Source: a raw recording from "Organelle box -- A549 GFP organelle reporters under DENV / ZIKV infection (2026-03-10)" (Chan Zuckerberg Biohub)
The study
Live A549 human lung adenocarcinoma cells, each well carrying one GFP-tagged organelle marker, were imaged in 3D every 6 h on a spinning-disk confocal in Dengue-infected, Zika-infected and two uninfected control wells.

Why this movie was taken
It is one field of many in a systematic collection, not chosen for what it shows, and may be uneventful. It comes from Dengue well C1. Left: GFP-tagged NPM1, a nucleolus marker, as a maximum projection that may not span the cells' whole depth (gamma 0.7, fixed contrast; the brightest parts can saturate). Right: the same field in label-free phase, one plane, reconstructed from brightfield. There are only 4 frames, at 0, 6, 12 and 18 h after the first; cells can move, divide or detach unseen between them. Virus was added a few hours before filming; the exact delay and dose are not given. No channel reports which cells are infected. Scale 0.353 µm per pixel; fluorescence is reduced in size. No correction for bleaching, drift or focus was added. Fields of one well may overlap and are not independent replicates.

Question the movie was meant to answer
Do the NPM1-GFP pattern, the nuclei, or the cells' shape and number change over 18 h in a Dengue-exposed well, and if so how, compared with uninfected and Zika wells?

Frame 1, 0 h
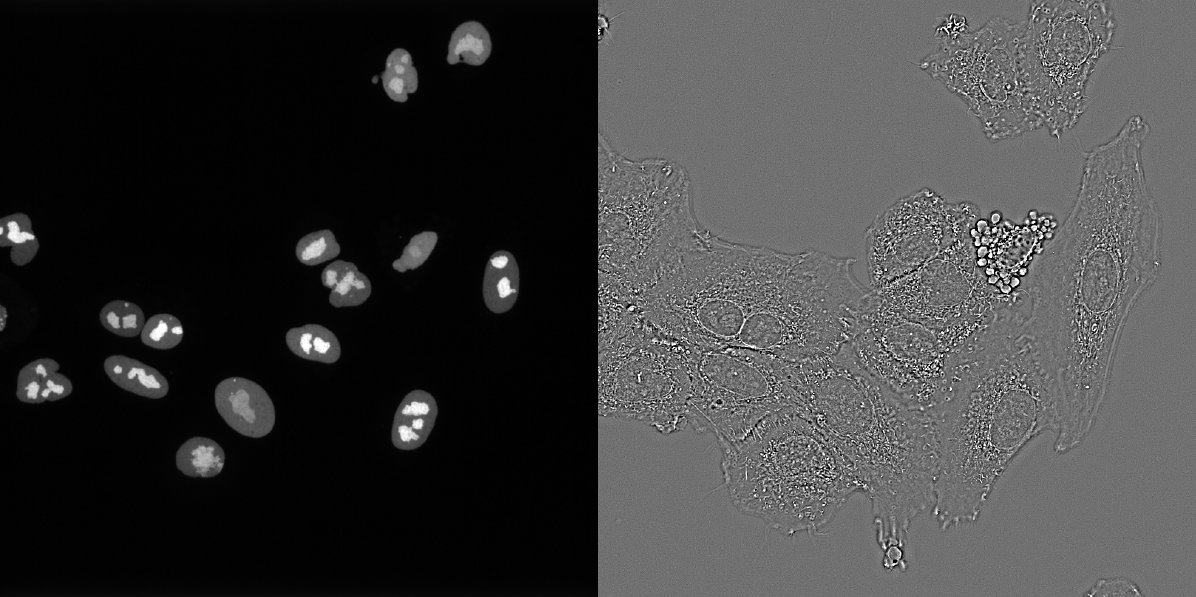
These are A549 lung epithelial cells, and NPM1-GFP marks where their nuclei assemble ribosomes. NPM1 is a pentameric protein that concentrates in the nucleolus's outer granular component by binding rRNA and ribosomal proteins (PMC4786410), while exchanging with a nucleoplasmic pool. Its partition between the two therefore reflects rRNA production and nucleolar integrity. Dengue copies its RNA on ER membranes in the cytoplasm, but in other studies flavivirus capsids, dengue's included, also enter nucleoli and bind ribosome-biogenesis factors (PMC7168633). The movie asks whether nucleoli, nuclei or cell survival change after exposure.

Most cells now look healthy: they are spread and adherent, and about fifteen nuclei are in view, many with compact, irregular nucleoli far richer in NPM1 than the nucleoplasm, as expected of active interphase cells. Two closely paired nuclei appear to share one broad cell, suggesting a binucleate cell or recent daughters. A cell cut by the field's edge has faint NPM1 throughout its cytoplasm, as in a cell entering or leaving mitosis. The population is already uneven. A few nuclei show weaker nucleolar contrast, one with a ragged-edged nucleolus, which could reflect expression level, cell-cycle stage or stress.

One cell is covered in blebs, and its narrow, misshapen nucleus holds mostly diffuse NPM1, with a trace in the cytoplasm. It could be dying, but uninfected A549 cells leaving mitosis bleb in the same way with NPM1 still in the cytoplasm, so recent division or reversible stress fits as well. Without an infection marker, neither the blebbing nor the nucleolar variation can be assigned to dengue.

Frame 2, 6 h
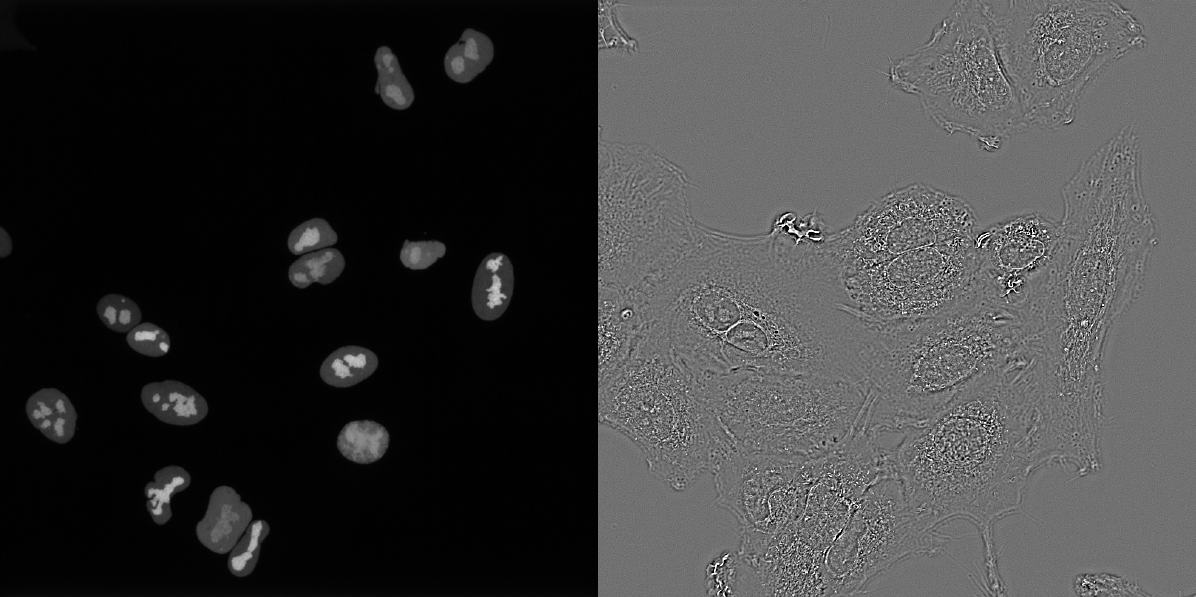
Some of these cells are still cycling. The cell whose nucleolus had ragged edges at 0 h has probably divided: two smaller, elongated nuclei with bright, compact nucleoli now sit near its old place, though a neighbour's large, weakly contrasted nucleus lies between them and migration from outside the field is possible. Its ragged nucleolus may therefore have been early disassembly before mitosis. A neighbour that probably had three sharp nucleoli now has a rounder nucleus with NPM1 spread in blotches throughout; its nucleolar NPM1 has fallen from about five times the nucleoplasmic level to about two. Prophase would explain this, because rRNA synthesis falls and condensing chromatin excludes released NPM1, but nucleolar stress could look similar. A cell just entering at a corner of the field carries NPM1 in its cytoplasm, again suggesting mitosis nearby.

Most other nuclei keep separate, irregular nucleoli, arguing against general nucleolar breakdown. NPM1 looks dimmer across the field, in nucleoplasm as well as nucleoli; another field of this well dims at the same time, so focus or illumination is likelier than a fall in ribosome production. The paired nuclei remain in one broad cell, favouring binucleation. The blebbed cell has lost most of its blebs and keeps an intact nucleus with an NPM1 patch, which argues against apoptosis and fits reversible blebbing or recent mitotic exit. Nothing here is specifically attributable to dengue.

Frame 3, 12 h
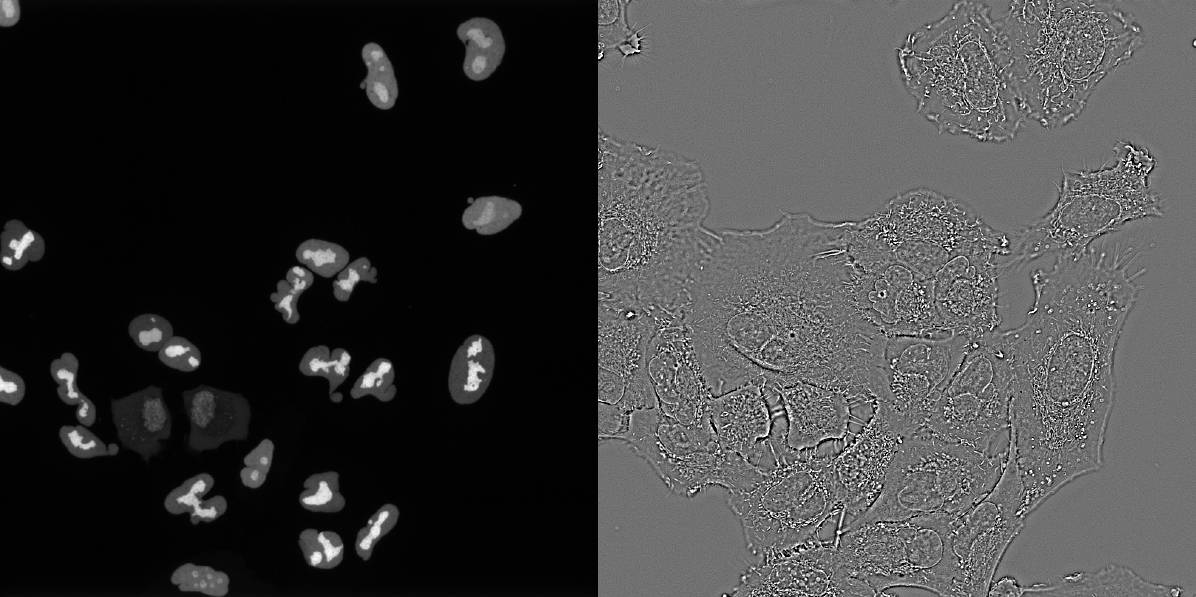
Recent cell division now dominates this field: about 16 visible nuclei have become 24, best explained by some six divisions plus two cells entering at the edges. Two neighbouring cells are probably in late telophase or very early G1. They face each other across a narrow gap, with NPM1 still partly in the cytoplasm and finely granular in the nuclei. As CDK1 activity falls, NPM1 normally returns through prenucleolar bodies as rRNA synthesis restarts.

A second probable pair is a little further along. The large, weakly contrasted nucleus seen at 6 h is gone, and nearby lie two smaller nuclei of similarly weak contrast with small round nucleoli, one with about five, each in a cell that still has a trace of cytoplasmic NPM1. The blotchy nucleus has gone too, and two indented nuclei with solid nucleoli lie nearby, favouring prophase over nucleolar stress. Similar new pairs suggest other unseen divisions, including one of two touching neighbours. Many newcomers are deeply lobed, perhaps from incomplete early-G1 reshaping or faulty chromosome segregation, yet their nucleoli have reassembled.

NPM1 brightness has recovered in cells that did not divide, so the dimming at 6 h was not bleaching. The formerly blebbed cell, still recognisable by its bright nucleoplasm and weak nucleolar contrast, has probably crawled about 30 µm away and spread, further evidence against death, while the binucleate cell persists. No general arrest or nucleolar collapse is evident here, but which cells are infected is unknown.

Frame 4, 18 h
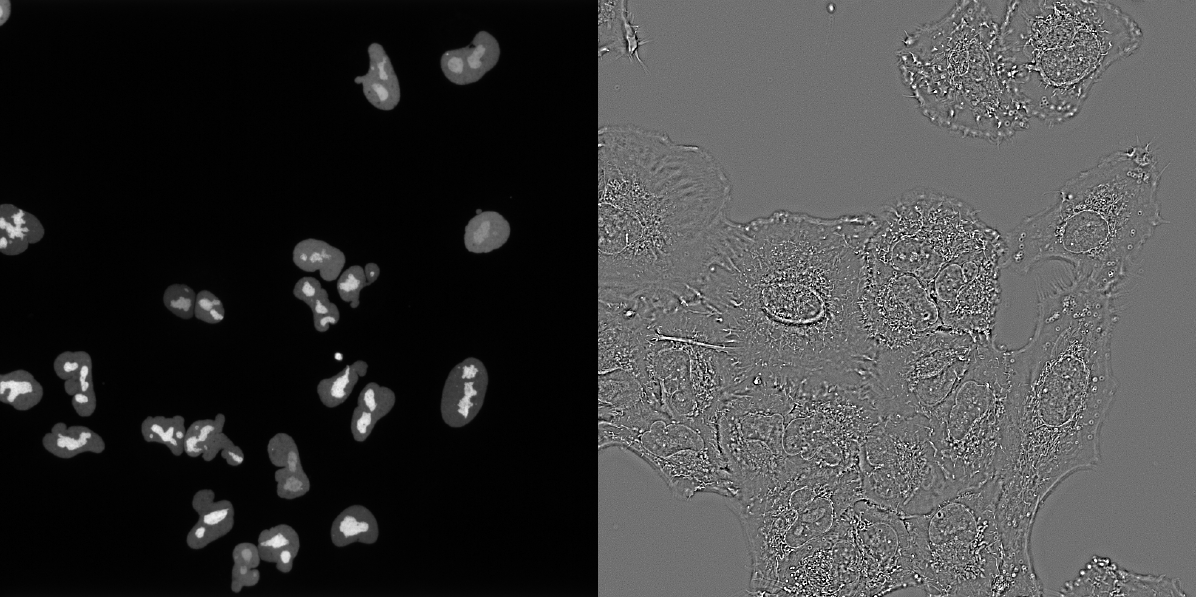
The cell pair that was finishing division has re-entered interphase. Both daughters have cleared NPM1 from the cytoplasm, and their finely granular nuclei now hold solid, branched nucleoli, so rRNA synthesis has probably resumed. They lie close together, spread and adherent. One now has a long side lobe with its own nucleolar patch, so it has become lobed while rebuilding its nucleus.

Lobes in other nuclei have persisted. One is now joined only by a thin neck and carries an NPM1 spot. This weakens my suggestion of incomplete early-G1 reshaping and favours lasting defects in chromosome segregation or the lamina. Two isolated neighbours not seen to divide also have more indented nuclei than at 0 h, so segregation errors cannot be the whole cause. A small, bright NPM1 body outside the nuclei could be a fragment or debris.

The nucleus above the lobed group, also newly indented, has lost more than half of its nucleolar area (about 45 to 19 µm²), with only a slightly brighter nucleoplasm. That fits reduced rRNA synthesis, stress or approaching mitosis. The binucleate cell persists undivided, but its two nuclei have drawn in: their combined projected area falls by about a third, from roughly 290 to 200 µm², while the elongated cell's nucleus stays the same size. They may have rounded up and become taller as the cell reshaped, or lost volume.

Nuclear number has plateaued at about 23, with no clear mitosis or death. Over 18 h these cells kept dividing and rebuilding nucleoli, but without infection status dengue's effect remains unresolved.

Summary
Nucleoli are built by ribosome production. NPM1 concentrates in their granular component through rRNA and ribosomal proteins, leaves as mitosis halts transcription, and returns as daughter nuclei re-form. At 0 h most of these A549 cells were spread interphase cells with compact nucleoli, although one blebbed cell had mostly diffuse nuclear NPM1. By 6 h one cell had probably divided, and another's NPM1 had become blotchy, probably in prophase. Between 6 and 12 h visible nuclei rose from about 16 to 24, through some six probable divisions plus two entries at the edges. One pair was caught in late telophase or very early G1 at 12 h, and a second still had traces of cytoplasmic NPM1. By 18 h the first pair had rebuilt solid nucleoli, and the count held at about 23. Many probable daughters had lobed nuclei, whereas the elongated cell and the binucleate cell, neither seen to divide, kept smoother ones, though the binucleate cell's nuclei shrank in projected area by about a third after 12 h. The blebbed cell probably survived and respread.

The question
Partly. Nuclear number rises between 6 and 12 h, with smaller, more crowded cells in the main cluster; three uninfected fields compared also gained nuclei, two of them clearly, so growth here is not evidently arrested. NPM1 redistributes mainly as expected around mitosis, and uninfected cells show the same cytoplasmic phase. The overall dimming at 6 h also occurs in another field of this well and reverses, so it is probably an imaging effect. Most nuclei keep distinct nucleoli, so there is no general nucleolar collapse, and no death is clearly seen. Nuclear shape differs most: deep lobing rises from about 1 in 13 measurable nuclei at 0 h to about a third at 12 and 18 h, against about 3 in 96 in the three uninfected fields, with intermediate levels in one Zika field and a second Dengue field. These are few fields, those within a well are not independent, and infection may be absent, early or confined to some cells, so the difference is suggestive and cannot be attributed to dengue.

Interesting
1. Nuclear lobing appears mainly in probable daughters, but two isolated cells not seen to divide also became more indented. Faulty chromosome segregation, weak lamina, light damage, infection or ordinary A549 variation could cause it; some lobed nuclei occur in an uninfected field too. I am fairly sure of the lobing, less sure of its link to division or virus. Image H2B and lamin every few minutes in infected and uninfected wells, then stain for dengue.

2. The binucleate cell's two nuclei keep unequal NPM1 at all four times, despite apparently sharing cytoplasm. One is about 1.5 times brighter in nucleoplasm and nucleoli alike, so partition is nearly equal and the difference lies in total NPM1. Unequal nuclear import, DNA content or thickness could explain this better than unequal rRNA synthesis. Confidence is moderate, because depth affects brightness. Test with full stacks, DNA content and photobleaching of each nucleus to measure import.

3. The blebbed cell probably recovers, yet its nucleolar contrast stays weak through 18 h, with nucleoli only about twice as bright as nucleoplasm. It may have just left mitosis at 0 h, as blebbing uninfected cells do, or survived stress with low rRNA synthesis, or simply express the tag differently. Confidence is low, since its identity across gaps is inferred. Track it with a caspase reporter, then measure EU incorporation and viral antigen.

